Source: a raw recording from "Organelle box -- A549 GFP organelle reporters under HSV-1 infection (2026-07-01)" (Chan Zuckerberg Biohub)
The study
Live A549 human lung adenocarcinoma cells, each well carrying one GFP-tagged organelle marker, are filmed uninfected or infected with mCherry-tagged herpes simplex virus 1 (HSV-1) at MOI 3. The collection pairs label-free phase with organelle, nuclear and virus signals.

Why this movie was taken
It is one field of the uninfected control (well A2, 9 fields) for the chromatin marker, to compare with infected well B2 (16 fields). It was not chosen for what it shows and may be uneventful. Top left: GFP-tagged H2BC21 (chromatin), maximum projection that may not span the cells' whole depth. Top right: label-free phase reconstructed from brightfield, one plane. Bottom left: the virus's mCherry channel, one plane; no virus was added to this well. Bottom right: Hoechst (DNA), one plane. Spinning-disk confocal, 0.351 µm per pixel. Only 7 frames, at 0, 3, 6, 9, 12, 15 and 18 h after virus was added to the infected wells; cells can move, divide or detach unseen between frames. Fluorescence is reduced in size and shown at gamma 0.7 with fixed contrast; the brightest parts can saturate. Bleaching, drift and focus are uncorrected. Fields of one well may overlap and are not independent replicates.

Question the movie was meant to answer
Without virus, what do the cells, their nuclei and their chromatin label look like over 18 h, and does anything change?

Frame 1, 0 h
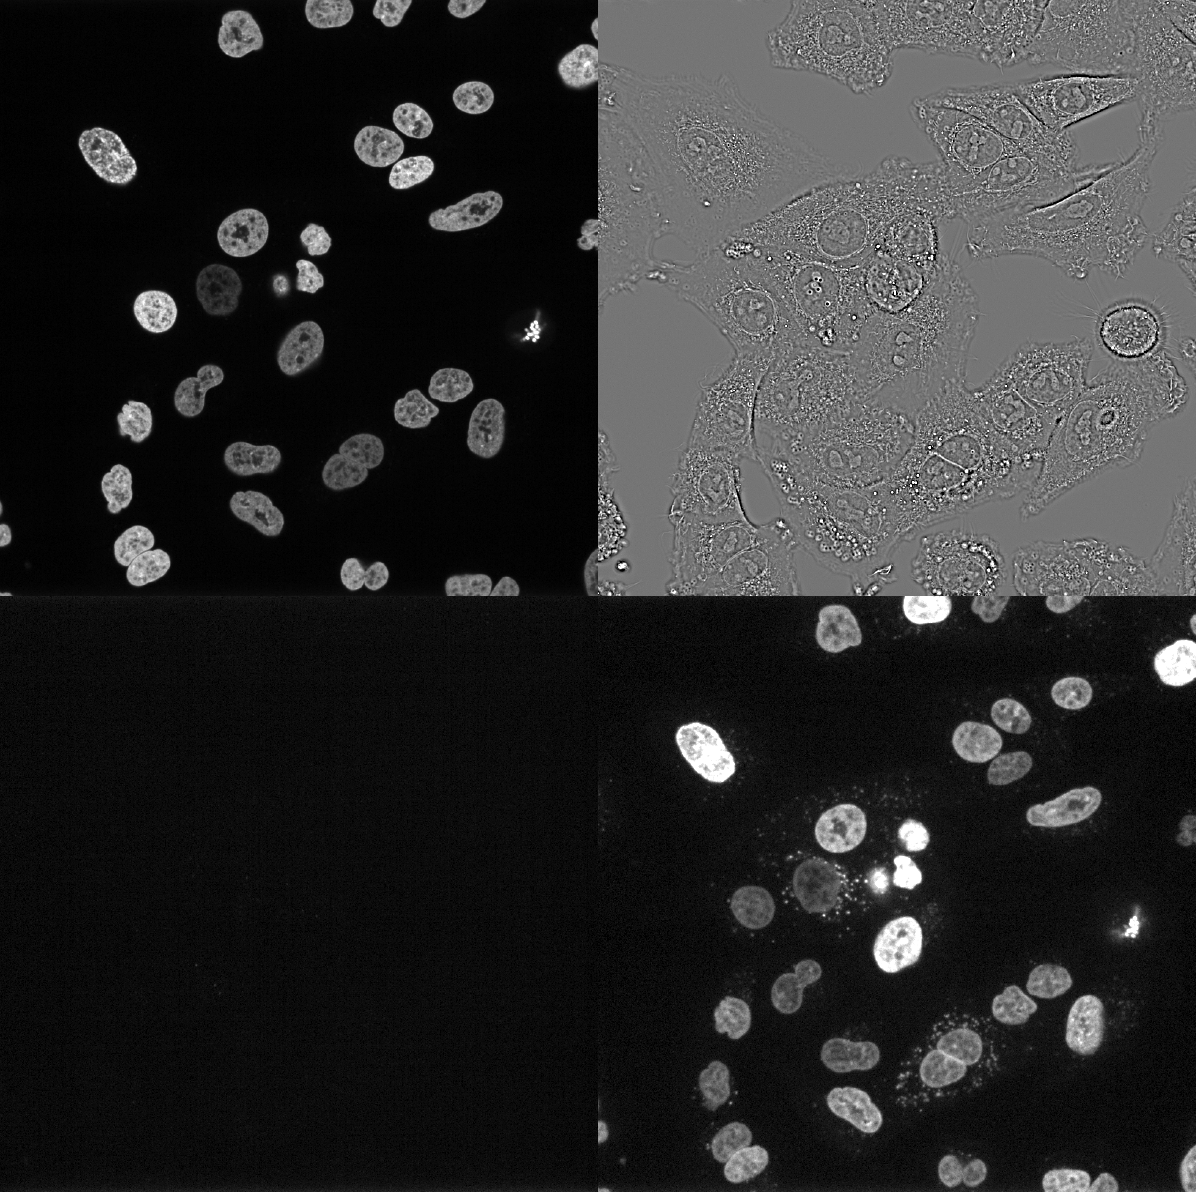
These are A549 lung adenocarcinoma cells, spread in flat epithelial islands with open substrate around them. H2BC21-GFP is a core histone built into nucleosomes, so it reports where chromatin lies, while Hoechst binds the DNA itself. HSV-1 replicates in the nucleus and in other work pushes host chromatin toward the nuclear rim; this uninfected well shows how nuclei look and change without that.

At 0 h most cells are in interphase: both labels fill the nuclei with textured chromatin and leave dark holes that match the nucleoli seen in phase. The mCherry channel is essentially empty, as expected without virus. One cell is in mitosis, rounded up on fine retraction fibres with its chromosomes condensed into a bright irregular cluster, probably prometaphase or metaphase.

The baseline is already varied. Several nuclei are lobed, and some sit in touching pairs, perhaps binucleate cells, consistent with an aneuploid tumour line. The H2B and Hoechst levels do not rank nuclei alike, so tag expression, dye uptake, DNA content and focal height probably all contribute. Near the centre, small, compact, Hoechst-bright nuclei may belong to dying or recently divided cells. Hoechst-only cytoplasmic dots around some nuclei lack H2B, so they are probably dye in lysosomes, or possibly mitochondrial DNA.

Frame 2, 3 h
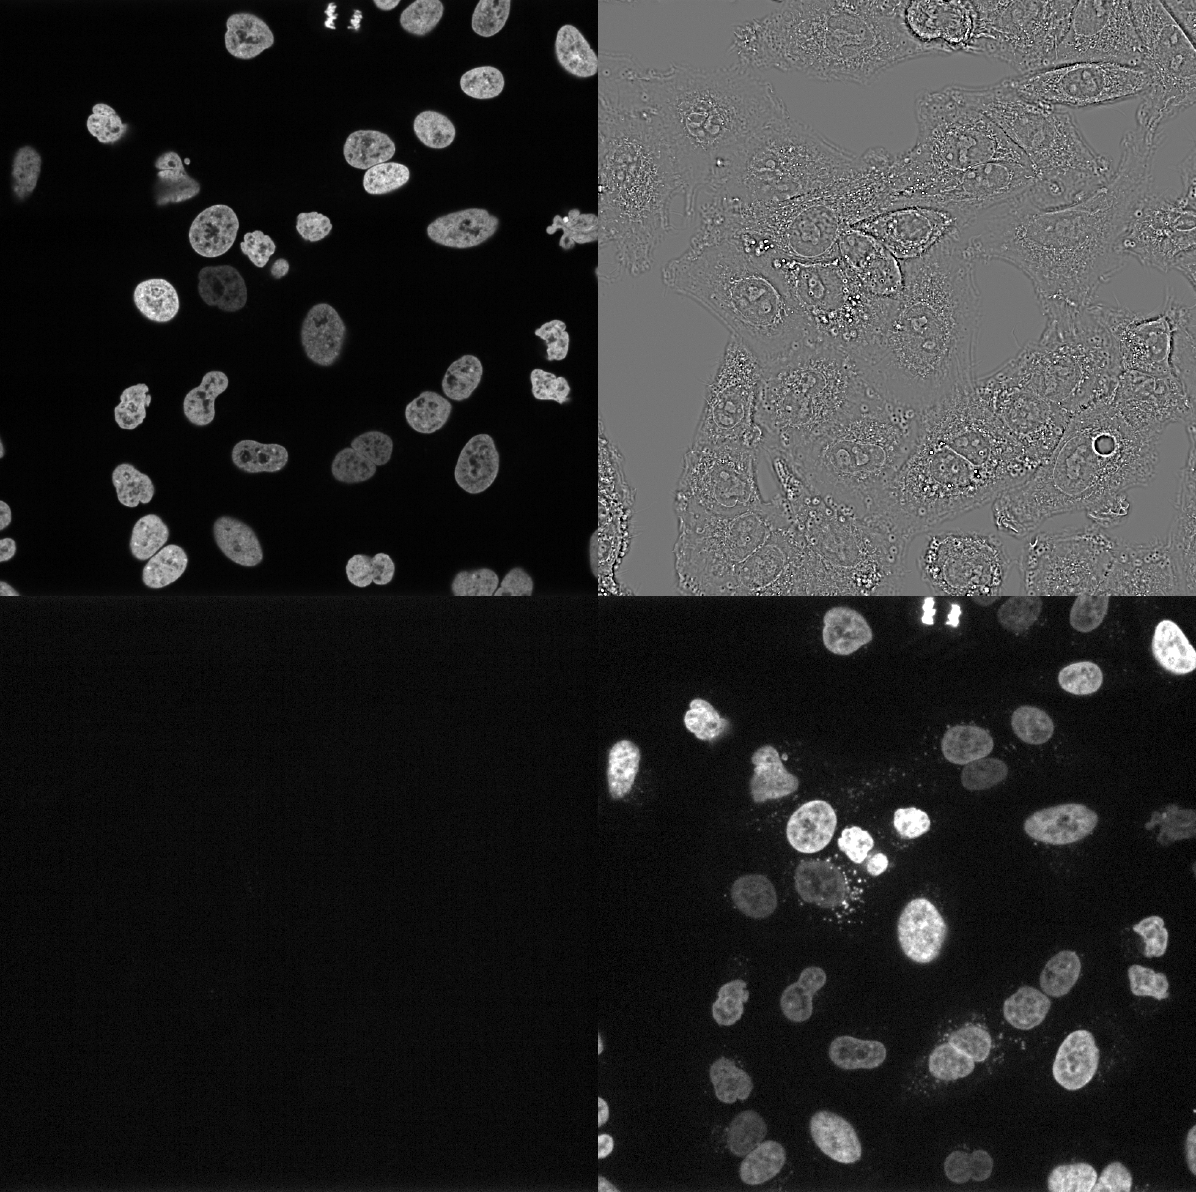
The culture is cycling. The cell that was in mitosis at 0 h has probably divided: its rounded body is gone, and flat cells there now hold two similar, crumpled, moderately condensed nuclei side by side. Daughter nuclei often look like this while chromatin decondenses and the envelope reseals and expands. At the top edge, a rounded cell is in anaphase, its sister chromatids pulled into two parallel, compact plates bright for both H2B and Hoechst. It is probably the cell whose Hoechst-bright nucleus lay there at 0 h, which would fit G2 DNA content.

A third cell, at upper left, has probably divided wholly between frames. Its nucleus, about 310 µm² at 0 h or twice the median, is replaced by two crumpled nuclei in separate flat cells, and together they carry nearly all of its H2B signal, in roughly equal shares. One lies beside a micronucleus-like dot, perhaps a missegregated chromosome. A nucleus with much weaker H2B at the left edge does not fit this pair and probably moved in with its cell.

The small, Hoechst-bright central nuclei persist in attached cells without obvious fragmentation, which weakens the dying-cell reading. Dumbbell and paired nuclei also persist, so these shapes last for hours. Other nuclei shift and round up as cells crawl. The mCherry channel stays empty.

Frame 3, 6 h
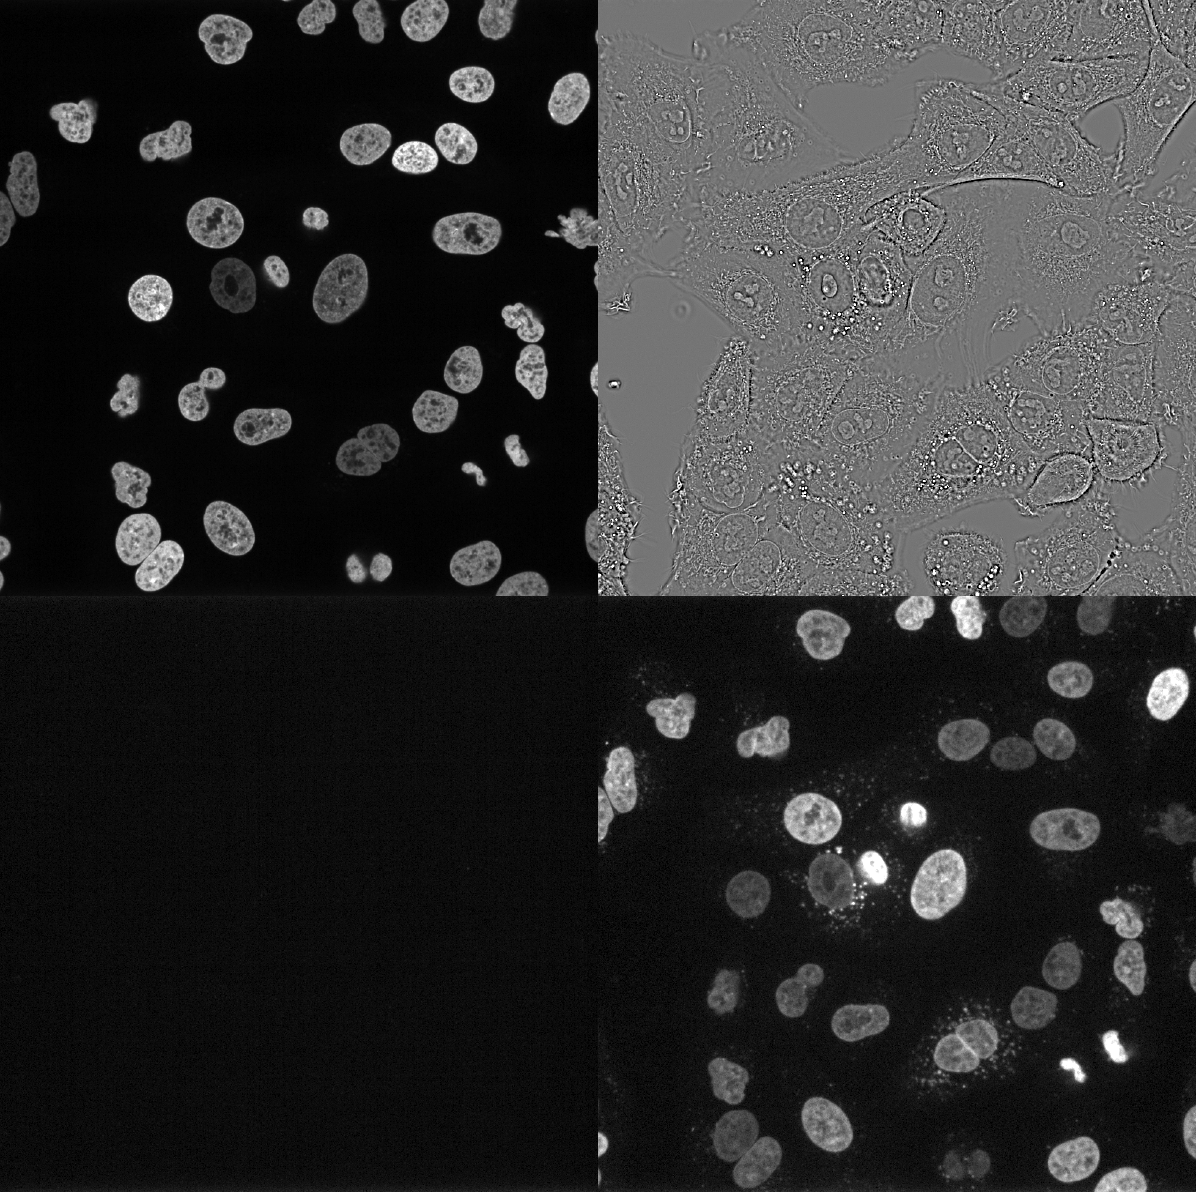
Two more divisions have moved forward, so this well is still proliferating. The anaphase plates at the top edge have become two separated, lobed, Hoechst-bright nuclei: the sister sets have decondensed and are re-forming interphase nuclei. At lower right, the large oval nucleus has gone and two small, highly condensed chromatin masses lie apart, under two adjoining, partly rounded cells. That cell probably entered mitosis and segregated its chromosomes within these 3 h, and is now in telophase or just past cytokinesis. The daughters of the first division remain crumpled but less compact, so their nuclei are slow to smooth out.

One touching pair in the upper centre has separated as its nuclei moved apart, so these were probably neighbouring cells rather than one binucleate cell.

Of the three small Hoechst-bright central nuclei, two remain. The upper one has shrunk from about 120 to 76 µm² and looks dense and split inside a drawn-in cell, so degeneration is again possible, though unproven. The mCherry channel stays empty.

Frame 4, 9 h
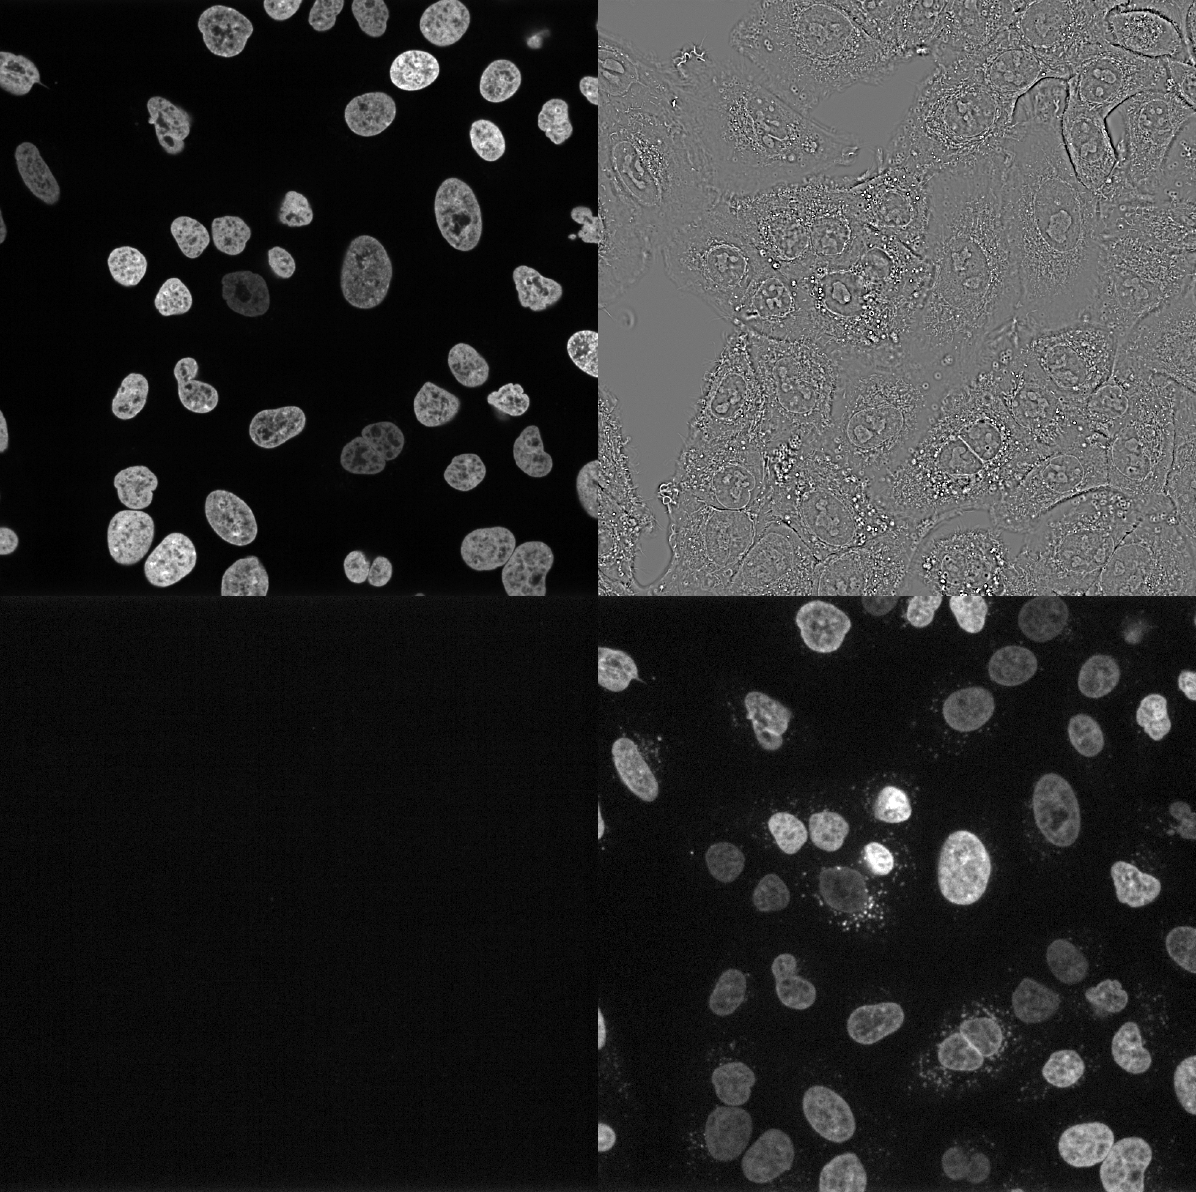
Proliferation continues: left of centre, two interphase nuclei have each been replaced by a pair of smaller, similar nuclei, so both cells probably completed mitosis between frames. The Hoechst signal supports this parentage: the Hoechst-bright nucleus gives way to a brighter pair, and the H2B-bright, Hoechst-dim nucleus to a dim pair, as expected if each lineage keeps its own tag and dye levels.

The lower-right telophase daughters have spread flat, and their chromatin has decondensed into larger, textured nuclei with nucleolar holes. Some crumpled nuclei at left have also become smoother. At the right edge, the nucleus that has looked frayed since 3 h is still lobed, with a small fragment beside it. Its H2B is no brighter than in ordinary interphase nuclei and its cell stays flat, so this is probably a misshapen interphase nucleus with a micronucleus-like body rather than a mitosis.

The 6 h suspicion of degeneration weakens: the dense, split central nucleus has enlarged from about 76 to 135 µm² as its cell spread, although its neighbour stays small and Hoechst-bright. The touching lower-centre pair persists, fitting a binucleate cell. The mCherry channel stays empty.

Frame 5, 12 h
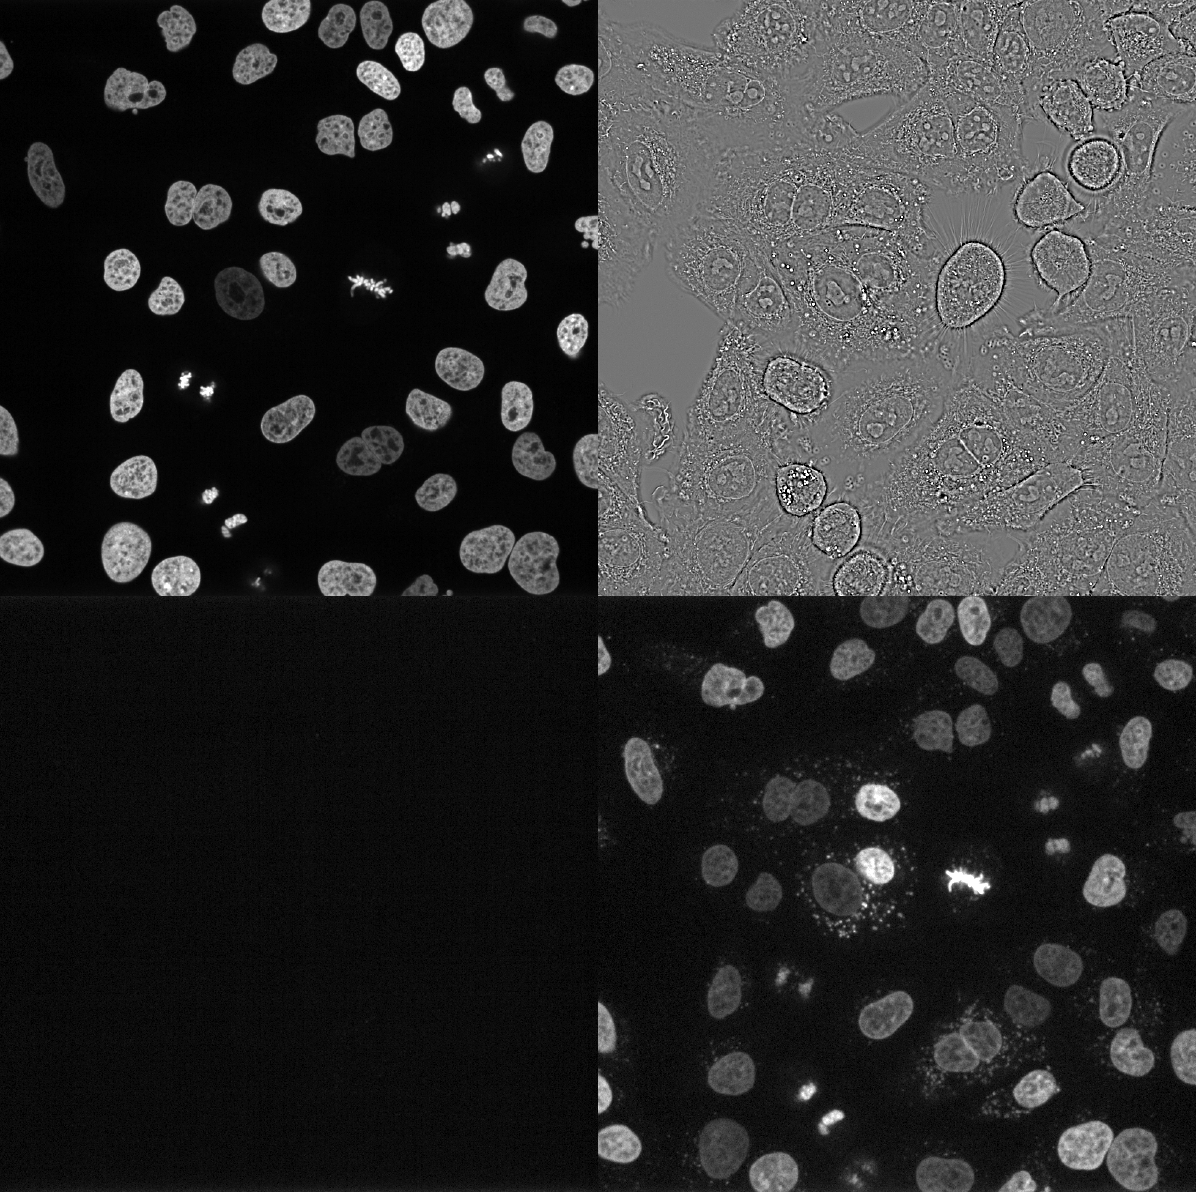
Mitosis peaks, although most cells remain in interphase: about seven cells are dividing or have just divided, caught at different stages, so entry was close but not synchronous. The large Hoechst-bright nucleus beside the central cluster has become a spiky metaphase or late prometaphase plate in a cell anchored by retraction fibres. The long-lived dumbbell nucleus has given two separated chromatid masses in one rounded cell, probably anaphase, so its odd shape did not block division. At lower left and upper right, large oval nuclei have been replaced by paired compact masses in separate rounded cells, as in telophase or just after cytokinesis. Another upper-right pair is already re-forming nuclei, a neighbouring rounded cell shows only sparse chromatin bodies, and one at the bottom edge shows only blurred chromatin, so the stage of those two is unclear.

In the upper centre, two more cells probably divided wholly between frames. The brightest H2B nucleus and its neighbour have each become two smaller nuclei of matching H2B and Hoechst level.

Both small Hoechst-bright central nuclei have enlarged and regained nucleolar holes, further weakening degeneration. The lobed right-edge nucleus persists with small satellite bodies, fitting interphase with micronuclei. The mCherry channel stays empty.

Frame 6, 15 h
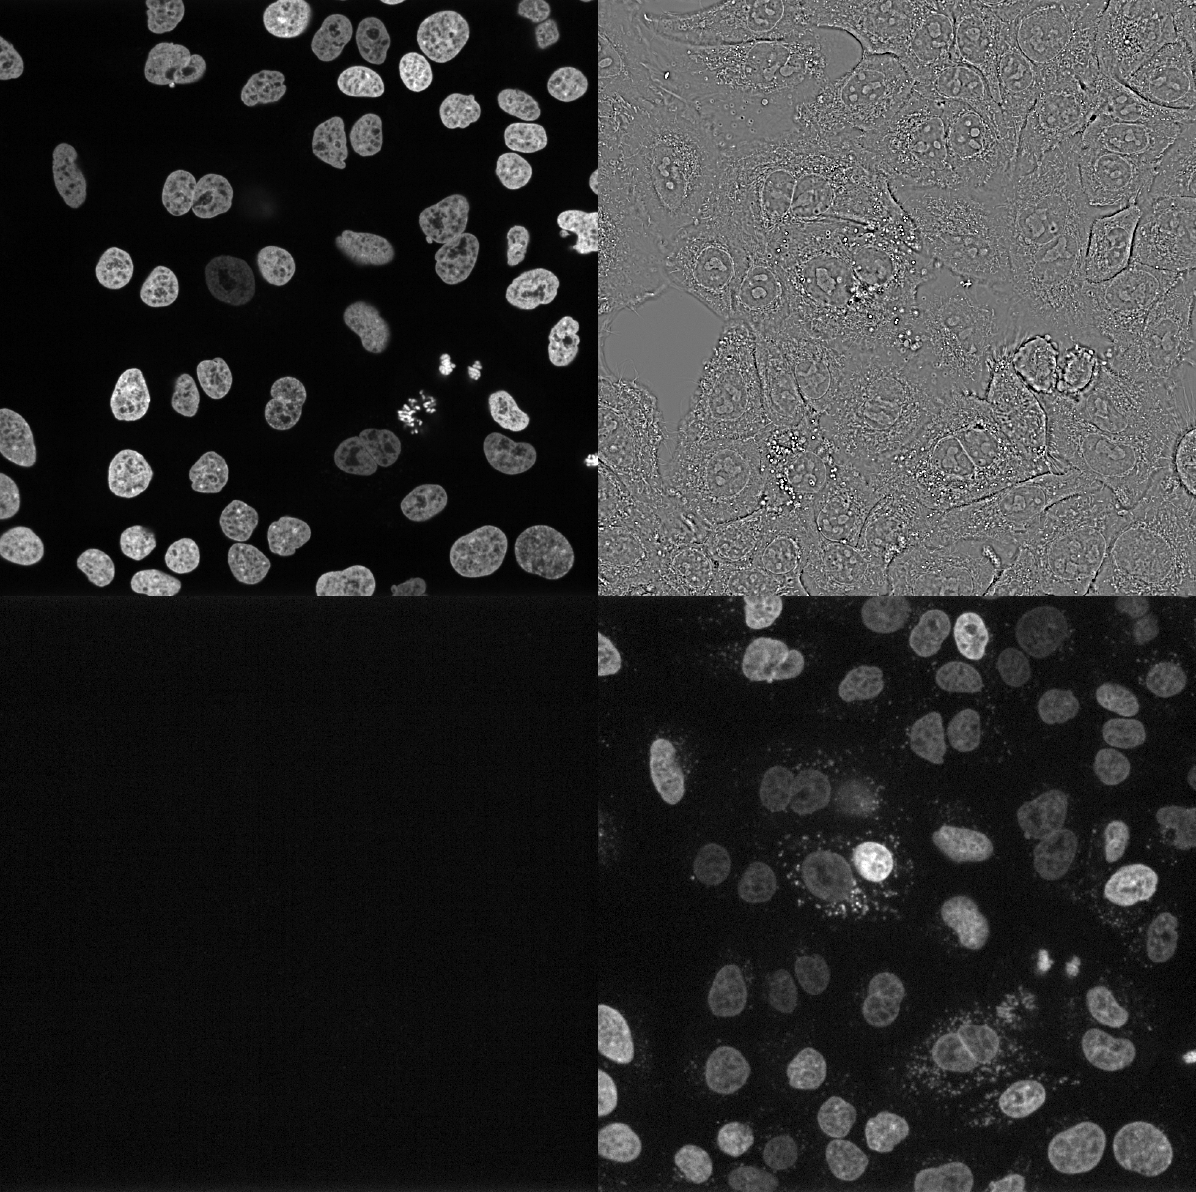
The 12 h wave of mitoses has largely completed, and its daughters have re-entered interphase. The central metaphase cell has probably produced the two elongated nuclei flanking its former position, which carry nearly equal H2B and Hoechst. The former dumbbell's chromatid masses are now two smooth nuclei with nucleolar holes, and the upper-right telophase pair has re-expanded into large touching nuclei, one with a small attached chromatin body, perhaps a lagging chromosome. The sparse-chromatin cell beside it was probably dividing too, since a new pair lies nearby. At lower left, four new nuclei stand where the telophase and bottom-edge cells had rounded up.

Other cells probably divided wholly between frames. Two large lower-left nuclei, one Hoechst-bright and one dim, give way to two brighter and two dimmer small ones. Below centre, an oval nucleus has become two touching lobes with equal H2B, probably daughters still pressed together.

Entry into mitosis continues: right of centre, one nucleus has become a prometaphase-like cluster of separate chromosomes, its neighbour is two compact masses in adjoining rounded cells, probably telophase, and a rounded right-edge cell holds condensed chromatin.

The upper small central nucleus has faded to a haze in both labels. No rounded cell is seen there, so it may have been lifted above the imaged depth; its fate is open again. The mCherry channel stays empty.

